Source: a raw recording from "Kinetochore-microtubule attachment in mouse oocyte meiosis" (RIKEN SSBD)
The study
The authors ask how the stability of kinetochore-microtubule attachments is regulated in space and time during meiosis I in mouse oocytes, examining Aurora B/C kinase and the phosphatase PP2A-B56.

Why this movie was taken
It is one of many recordings of oocytes expressing different green fusions: mNeonGreen-Nsl1 (Nsl1 is a kinetochore protein), PP2A-B56ε-mNeonGreen, or PP2A-B56ε-mNeonGreen-Nsl1, which joins the phosphatase subunit to Nsl1. The file name lists the first and third; which one this oocyte had is not recorded. Left panel: confocal fluorescence, maximum projection of 17 planes 1.5 µm apart; green is the fusion, magenta is H2B-mCherry (chromosomes). Right panel: transmitted light, middle plane only. 60 frames, about 15.1 min apart, 0 to 891.3 min; field 30 µm, 0.068 µm per pixel. The stage at the first frame is not recorded and no treatment time is given. Projection hides depth, and the long interval can miss fast steps. Images are smoothed, with fixed contrast per channel; a weak channel can show mostly background. Bleaching is uncorrected. Jumps of the whole field are probably microscope re-centring. The recording was not chosen for what it shows.

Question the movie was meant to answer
How do the chromosomes and the green fusion behave over time in an oocyte expressing one of these fusions?

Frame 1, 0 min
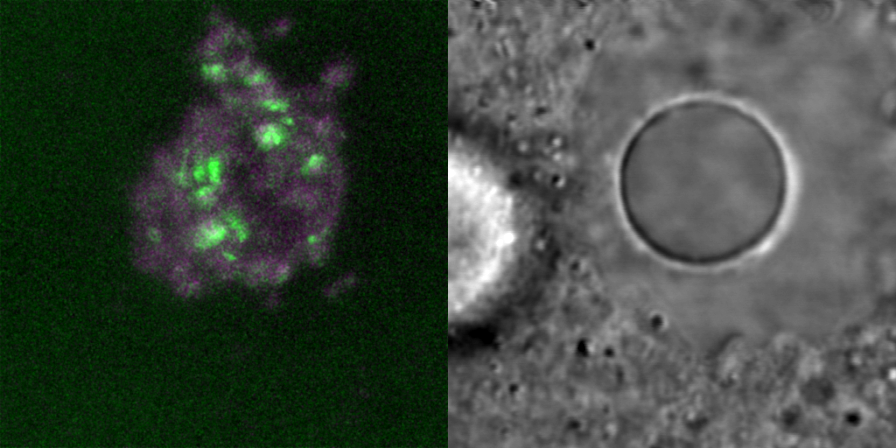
The cell is a fully grown mouse oocyte, apparently still in prophase I with its nucleus, the germinal vesicle, intact. In transmitted light, smooth nucleoplasm gives way to granular cytoplasm, and a large round nucleolus about 11 µm wide sits inside. H2B-mCherry marks diffuse chromatin draped around the nucleolus, with strands reaching outward and no separate condensed bivalents. This resembles the "surrounded nucleolus" arrangement of oocytes close to being competent to resume meiosis. The fusion already sits in discrete patches on this chromatin, several close to the nucleolus. These are probably clustered centromeres, which would fit Nsl1, a Mis12-complex subunit, targeting there before any spindle exists.

In other mouse oocytes, Cdk1 activation breaks down the nuclear envelope, and 20 bivalents condense. An acentrosomal spindle then captures their kinetochores over hours, before homologues separate and a polar body is extruded. Aurora B/C phosphorylates outer kinetochore proteins and loosens microtubule attachments, while PP2A-B56 opposes it and stabilises them.

Tethering B56ε to Nsl1 asks whether extra phosphatase at kinetochores stabilises attachments too early, with Nsl1 alone as the control. Kinetochore-like foci cannot tell those two fusions apart, so any later behaviour must be read without knowing which this oocyte carries.

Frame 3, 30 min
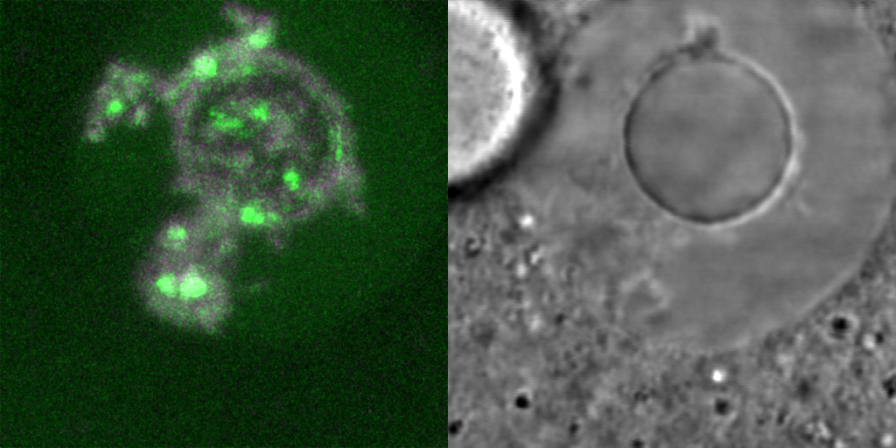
The oocyte is still in prophase I, but its nucleus has abruptly started taking in the fusion. At 0 and 15 min the smooth nucleoplasm is darker in the fusion than the cytoplasm. By 30 min its haze has about doubled and exceeds the cytoplasm, which has not brightened, and the fusion now coats the chromatin as well as the centromere patches. A clear border still separates nucleoplasm from granular cytoplasm, and the nucleolus is the same size.

Continuing translation of injected mRNA should also brighten the cytoplasm, so it explains this poorly. The fusion has probably moved into the nucleus, by faster import or slower export, and is held there partly on chromatin. A loosening of the nuclear barrier alone should only even out the two compartments. Such a switch could be an early sign of Cdk1 activation, though no kinase is reported here. H2B-mCherry brightens too, which could reflect more protein, denser chromatin or a change in focal depth.

H2B-mCherry now outlines the nucleolus as a clearer ring, and chromatin lobes reach into the nucleoplasm, the largest carrying some of the brightest foci. The nucleus may have rotated or its chromatin shifted, possibly as an early step towards condensation, but no separate bivalents are resolved.

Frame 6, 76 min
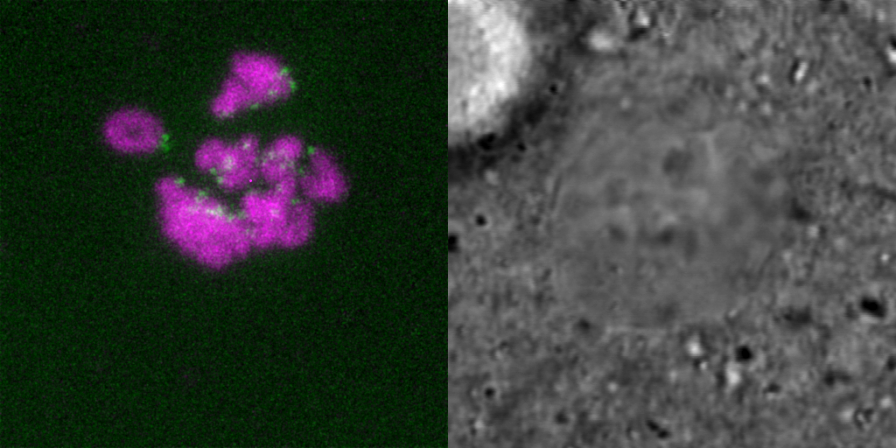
The oocyte has resumed meiosis: its nuclear envelope broke down between 30 and 45 min, when the nuclear border and nucleolus both vanished and the nuclear haze of fusion was lost. Rising Cdk1 activity probably drove this, disassembling the nucleolus and letting nuclear fusion mix into the cytoplasm.

Condensation followed quickly. H2B-mCherry marks a tangled mass at 45 min, but by 60 min a ring-shaped bivalent about 4 µm wide stands apart, and by 76 min its hole has narrowed. Most other bivalents still overlap. The large fusion patches have given way to many small, dimmer foci at chromosome edges, so clustered centromeres have probably separated into individual kinetochores; dilution of the nuclear pool could add to the dimming.

Many foci face the interior of the group, with arms outward, as if kinetochores point toward a central microtubule mass. A granule-poor zone about 15 µm wide now surrounds most chromosomes, probably the early spindle region, though microtubules are unlabelled.

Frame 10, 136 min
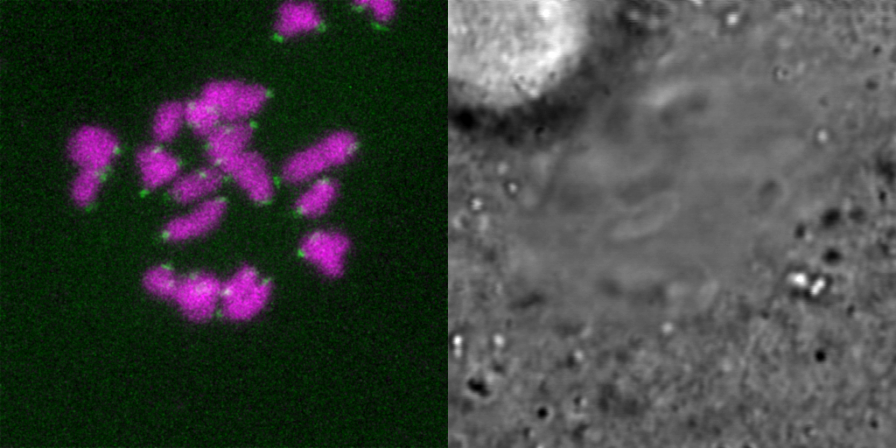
The oocyte has moved into prometaphase I: its bivalents have come apart and are probably being pulled on by a growing spindle. The set has been spreading since 76 min, from about 16 µm across to 21 µm at 91 min, 24 µm at 106 min and 26 µm by 121 min, when some bivalents already reach the edge of the field. At 91 and 106 min the bivalents still surround a small open centre, with many fusion foci facing it. The granule-poor zone has also enlarged and lengthened, which fits spindle assembly pushing organelles aside.

Kinetochore arrangement changes most at 121 to 136 min, while the visible spread no longer grows. Several bivalents are now rods, one near the centre about 5 µm long with foci at its two ends, as expected when homologous kinetochores are drawn apart while chiasmata hold. Others remain compact or lie at different angles, and no metaphase plate has formed, so any bipolar tension is probably partial. Projection and rotation could also alter apparent lengths.

The foci persist, so the fusion stays on kinetochores, but rod shape alone does not show stable attachment or extra phosphatase.

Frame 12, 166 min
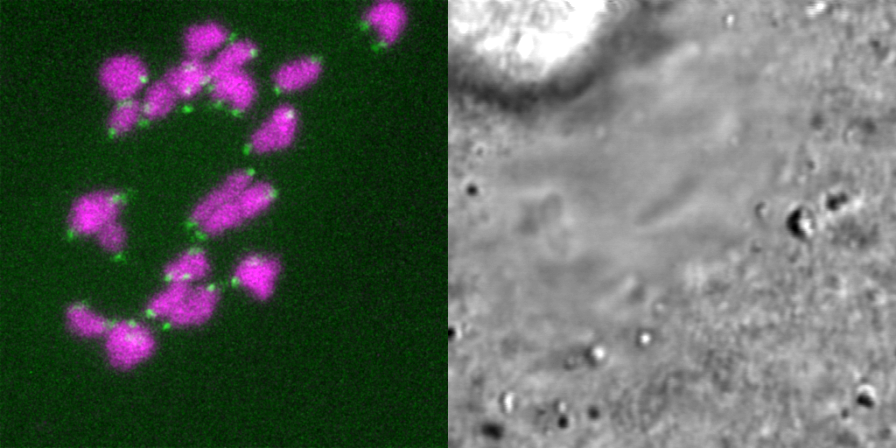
The bivalents are still in prometaphase I and are moving from the middle of the group to its edge, probably sliding along the surface of the growing spindle. At 151 min several still occupy the centre. By 166 min most lie around a largely chromosome-free space, with many fusion foci on their inner sides and chromosome arms outward. In other mouse oocytes, bivalents form such a "prometaphase belt" around the spindle before congressing. This could be its beginning, though projection hides whether the two central rods lie above or below the spindle.

Those rods lie side by side, with foci at their ends, along the same diagonal as faint streaks in the granule-poor zone. The streaks may be microtubule bundles, giving a likely spindle axis. Several foci now stand slightly off the chromatin, suggesting pulling on centromeres, but other bivalents remain compact or misaligned, and one stays far out. Attachments are thus probably still mixed, and no plate has formed.

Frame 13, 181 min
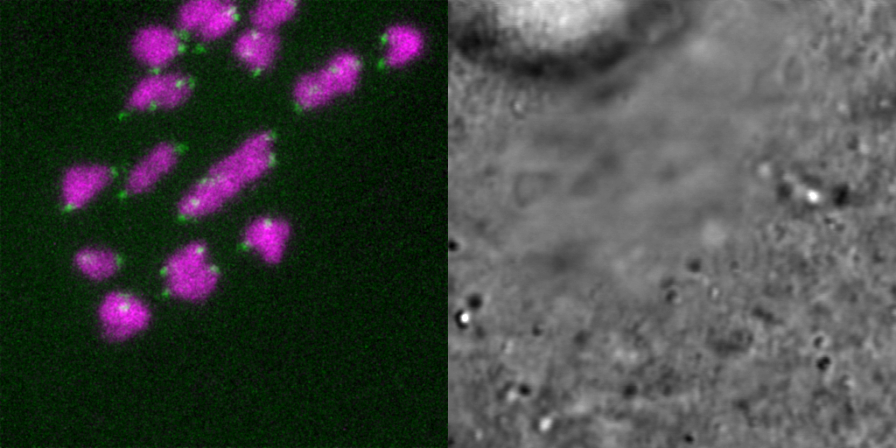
The bivalents are still in prometaphase I, but more of them now lie along a shared axis, probably because sister kinetochore pairs are being pulled toward opposite sides of the spindle. A slim bivalent about 4 µm long now stands clear, with fusion foci just beyond both ends, as expected if its homologues are under opposing pull. It runs parallel to the central chromatin rod and to faint streaks in the granule-poor zone, which strengthens the proposed spindle axis.

The central rod has reached about 8 µm. Its foci lie along its length as well as at its ends, so it is probably the two neighbouring bivalents sliding past each other and overlapping, rather than one stretched bivalent.

The clumps have loosened, and chromosomes now occupy part of the space that was empty at 166 min, so the prometaphase-belt reading looks weaker, though rotation under projection could also fill that gap. Several bivalents remain compact, with foci at varied angles, and no plate has formed.

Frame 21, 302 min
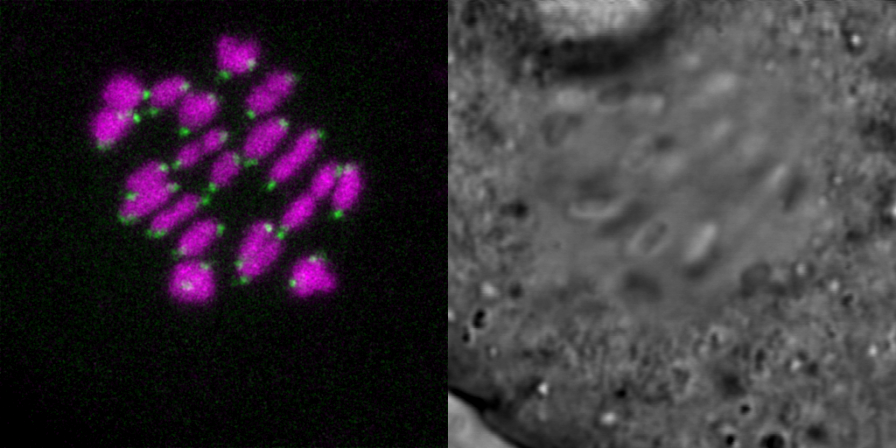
The oocyte is still in prometaphase I, but most of its bivalents are now under opposing pull along one spindle axis and are gathering toward a plate. Most become parallel rods by 227 to 242 min, with fusion foci just beyond both ends, as expected when sister kinetochore pairs of each homologue face opposite poles. Congression is slower: the set's full spread along that axis falls from at least 29 µm at 181 min to about 18 µm by 272 min and 17 µm by 302 min, leaving a broad, loose band across it. Several peripheral bivalents stay compact, one with a focus over its middle; they may be tilted in depth or not yet bioriented.

About 20 chromatin bodies can be distinguished. The 8 µm rod resolved into separate bivalents by 196 min, supporting overlap. Short bars in transmitted light now match bivalents in shape and orientation, so some streaks I took for microtubules may have been chromosomes.

The cytoplasmic haze of fusion fades almost to background while the foci persist, perhaps through turnover, bleaching or depth. Alignment alone cannot identify the fusion.

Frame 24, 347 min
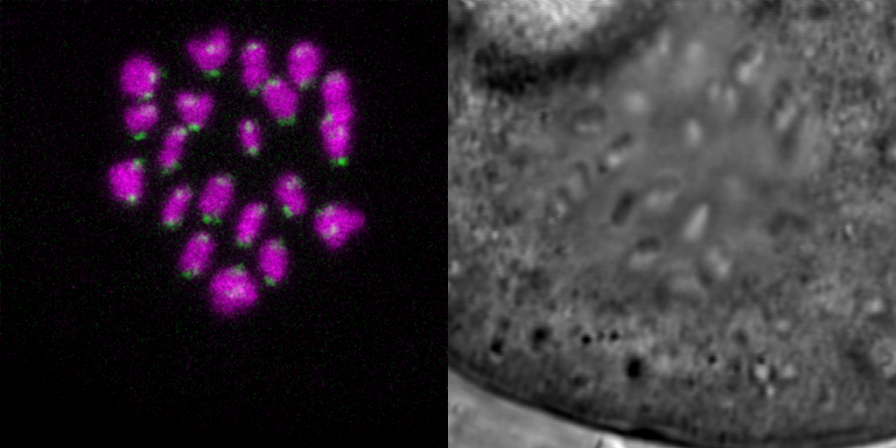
The oocyte remains in meiosis I with its homologues joined, but its spindle has probably turned, tilting the bivalents partly toward the viewer. The shared axis barely changes by 317 min, then steepens by 332 and 347 min. Most bivalents now lie nearly at right angles to the cell edge below them and look shorter, many about 3 µm or less. Fusion foci still mark opposite ends of most rods, but more overlap chromatin, as expected if kinetochore pairs lie increasingly above one another.

The group has also opened from a band into a patch about 17 by 19 µm, with about 20 bodies distinguishable, consistent with a loose plate seen more face-on. Reduced tension and renewed scattering along the spindle could look similar, and unlabelled microtubules leave this open. The narrowing I called congression at 302 min may therefore have been partly a viewing effect.

About five hours after envelope breakdown, there is no anaphase, which is normal timing for mouse oocytes and does not identify the fusion.

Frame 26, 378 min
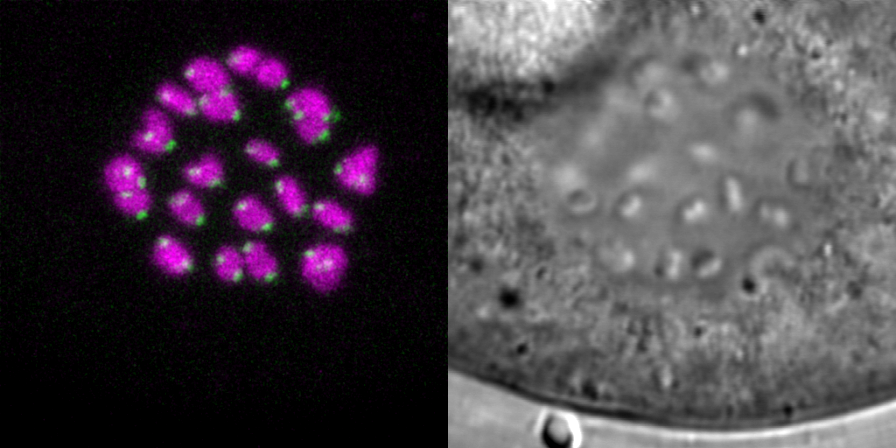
The meiosis I spindle is probably turning and tipping as one body, carrying the still-joined homologues with it. The bivalents' shared axis swings through upright by 363 min and then faster, ending about 50° from its 347 min direction. Peripheral bivalents move around the group in the same sense between 363 and 378 min, but only by about 25 to 35°, so the motion is coordinated rather than individual flipping. The cell edge barely changes, but a round oocyte rolling would look similar.

By 378 min most bivalents appear short and rounded, and they form a disc about 18 by 17 µm within a rounder granule-poor zone. In most bivalents the focus at one end overlaps chromatin while the opposite one stands clear, suggesting a common tilt in depth. An axis approaching the line of sight would also make its projected direction change quickly. Many bivalents also appear together in the single transmitted-light plane. This favours a loose plate viewed obliquely over the renewed scattering I left open at 347 min.

The foci remain at opposite ends of most bivalents, consistent with maintained biorientation, and anaphase has not begun.

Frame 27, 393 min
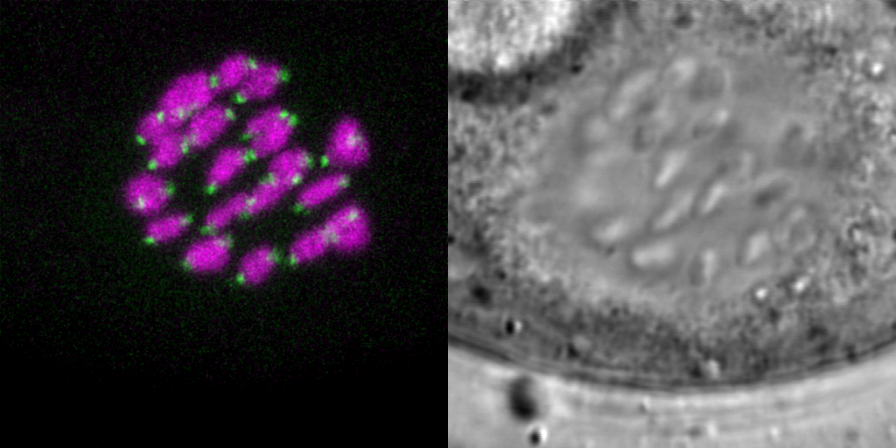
The spindle has probably tipped back towards the imaging plane with its homologues still joined, so the bivalents are seen more side-on. Their shared axis has turned by roughly 80 to 90° since 378 min, and many are again parallel rods about 4 µm long, with fusion foci just beyond both ends. One 15 min interval cannot show whether the spindle reversed, kept turning or tipped through the vertical.

The longer rods and clear end foci support foreshortening, rather than lost tension, as the cause of the earlier shortening. However, the group still spans about 16 µm along its axis, with three bivalents almost end to end. With the axis nearer the imaging plane, tilt alone explains this less well, so the plate I favoured at 378 min is probably looser, with bivalents still scattered along the spindle.

Paired end foci fit maintained biorientation, though a few rounded bivalents remain ambiguous. About six hours after envelope breakdown, anaphase has not begun.

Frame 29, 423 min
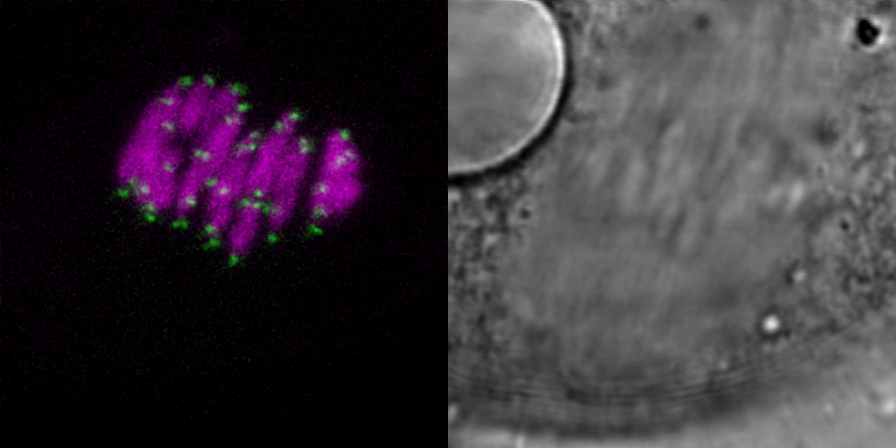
The homologues are gathering into a more compact band, probably a metaphase plate forming, while their shared axis keeps turning. That axis steepens by about 15 to 20° at each step, and spread along it falls from about 16 µm to 11 µm by 423 min. The bivalents now look longer and slimmer, with fusion foci concentrated along two opposite edges, many standing just off the chromatin, as expected under opposing pull. Interior foci show that some bivalents remain staggered or overlap in depth.

Since the rods did not shorten, tilt explains this narrowing poorly, which supports real congression. The oocyte may itself be rolling, because a large smooth inclusion, perhaps injection oil, came into focus as the axis turned.

The granule-poor zone has elongated along the same axis, with faint streaks beyond the chromosomes that are probably spindle fibres. No homologue separation is visible nearly six and a half hours after envelope breakdown.

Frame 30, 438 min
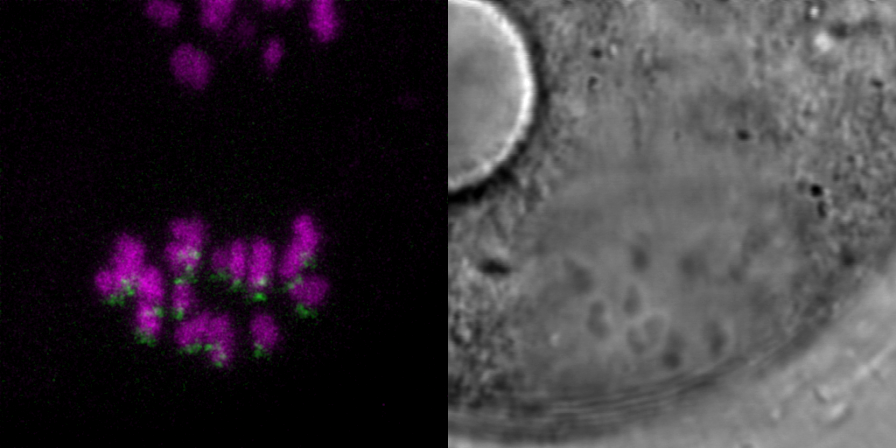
The oocyte has entered anaphase I: the homologues joined at 423 min have separated into two sets travelling toward opposite ends of the spindle. Centres of the sets are now at least 17 µm apart, and one set is close to the cortex, while the other partly leaves the field. APC/C has probably activated separase, which cleaves arm cohesin and releases the chiasmata.

In the cortical set, fusion foci lie mainly on the cortex-facing side of the chromosomes, with arms trailing, as expected when kinetochores lead. Clustered foci fit sister kinetochores moving together. Few foci appear on the inner set, perhaps because its leading side is out of view.

The cortical set is staggered over about 10 µm, from uneven movement or an oblique view. No chromatin bridge crosses the visible gap, but correct segregation cannot be scored. The cell edge shows no polar body bulge yet. Onset roughly 6.5 hours after envelope breakdown does not identify the fusion.

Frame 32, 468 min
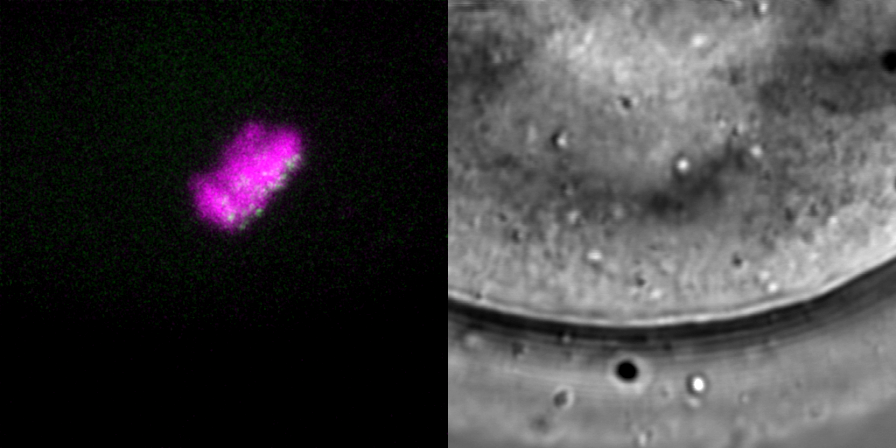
The oocyte has moved through late anaphase into telophase I and is dividing: by 453 min a second membrane line has cut in between the cortical homologue set and the deeper cytoplasm, about 20 µm below the cell surface. This is probably the cytokinetic furrow. It marks off a broad cap of cytoplasm rather than a small bud, suggesting an unusually large polar body. In other mouse oocytes, cleavage comes out near-symmetrical when the anaphase spindle does not push into the cortex to form a protrusion [PMC6168559]. Completion of the cut is not visible, and the membrane line is out of view at 468 min.

The cortical set meanwhile pulls together, from about 15 µm across to 11 µm at 453 min, still ragged with a gap inside, and to a bar about 9 by 5 µm at 468 min. H2B-mCherry brightens as it packs, probably from overlap and denser chromatin. Spindle poles focusing the kinetochores and chromosomes sticking together could both contribute, so the earlier stagger was probably uneven travel that later resolved.

Fusion foci line mainly the bar's cortex-facing edge at 468 min, so kinetochores still lead and the fusion persists there through separation. The gap to the cell edge has widened from about 2.5 to 6 µm. The partner set is out of view.

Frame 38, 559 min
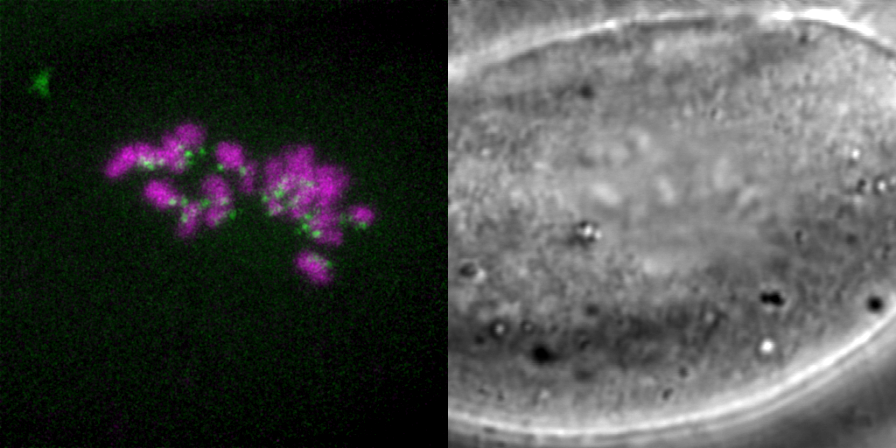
The separated chromosomes have come through exit from meiosis I without forming a nucleus and are now dispersing, as expected of the transition to meiosis II. H2B-mCherry stays in a compact mass about 8 µm wide at 499 min, loosens by 529 min, then spreads faster, to about 13 µm at 544 min and 18 µm at 559 min. Many bodies now carry fusion foci near one end, unlike the two-ended bivalents, which fits telocentric dyads with sister kinetochores close together. Renewed Cdk1 activity and microtubule forces probably drive the scattering, within a granule-poor zone that could be a new spindle region.

The membrane line that cut in at 453 min is visible again at 499 min and, by 559 min, encloses these chromosomes in a lens-shaped cell body about 25 to 28 µm thick. The set followed is the cortical one, so this body is probably a large first polar body, or one half of a nearly equal division. A shallow section through a rolled oocyte is less likely, because the boundary recurs on the same side of the set. The scattering would then be prometaphase II proceeding in a daughter with plenty of cytoplasm.

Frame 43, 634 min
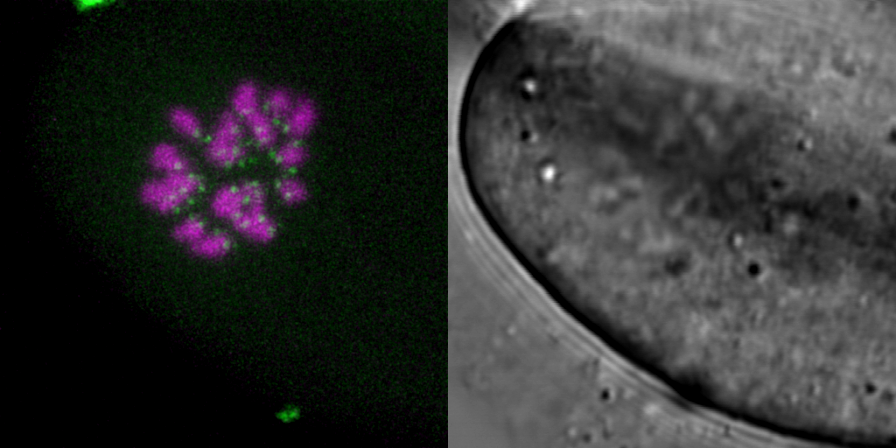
The chromosomes are in meiosis II prometaphase and have probably congressed from a scattered spread into a loose metaphase II plate. Dispersal peaks at 574 min, when they span about 22 µm along an elongated granule-poor zone, probably the new spindle. At 589 min two still lag toward one end; by 604 min the set is about 12 µm wide with no outliers. Motor-driven congression and growing bipolar attachment could explain this, though tilting under projection may exaggerate the narrowing. In other mouse oocytes, individualisation and congression in prometaphase II took about 70 min [PMC6680117], close to the interval here.

At 619 and 634 min the chromosomes form a rosette, with arms outward and many fusion foci facing inward, as expected of a plate of telocentric dyads seen nearly end-on. Sister kinetochores would then lie partly over each other, so biorientation cannot be judged.

The cell body keeps its lens shape, about 25 µm thick, with one rounded end and a second boundary on its deep side, so it is probably still the large polar body suggested at 559 min. Orderly congression does not argue against this, since such a body could hold enough cytoplasm to build a spindle. The fusion stays on kinetochores, and sisters have not visibly separated.

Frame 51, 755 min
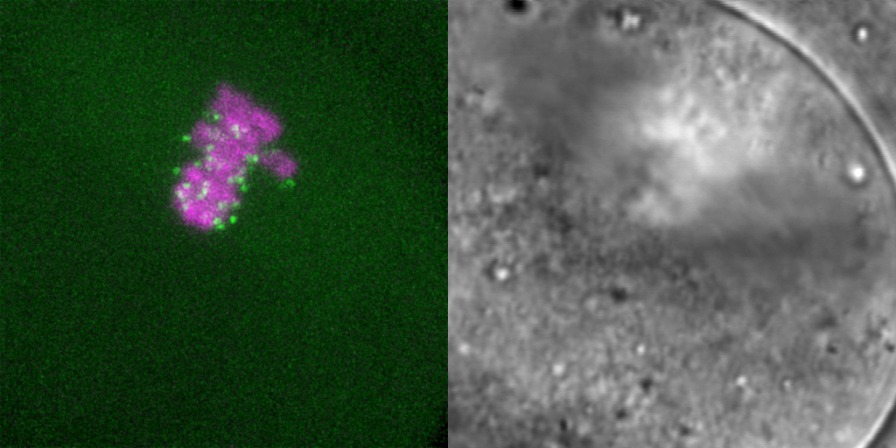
The oocyte probably holds a metaphase II plate, now seen nearly side-on. The rosette persists to 680 min, with about 20 dyads and foci still mostly facing inward. It then loosens into a less ordered patch at 695 to 710 min, and by 740 min has become a single dense bar about 10 µm long and 5 to 6 µm wide.

Smooth, granule-poor zones flank this bar, as expected of the two halves of a spindle. At 755 min fusion foci stand off both long edges, fitting sister kinetochores pulled toward opposite poles. A turning spindle or rolling cell would explain the rapid change and supports the end-on reading at 634 min, though further congression may contribute.

One chromosome lies about 2 to 3 µm off the bar by 755 min, with foci on its outward side; its attachment may be faulty or still correcting. The sister sets have not visibly separated.

The cytoplasmic haze of fusion, almost gone late in meiosis I, has been rising since about 544 min. Such a recovery argues against bleaching as the sole cause of the earlier fade, and fits new synthesis or a different depth. It does not tell which daughter this is, and the broader profile at 755 min could be the lens-shaped body turned face-on.

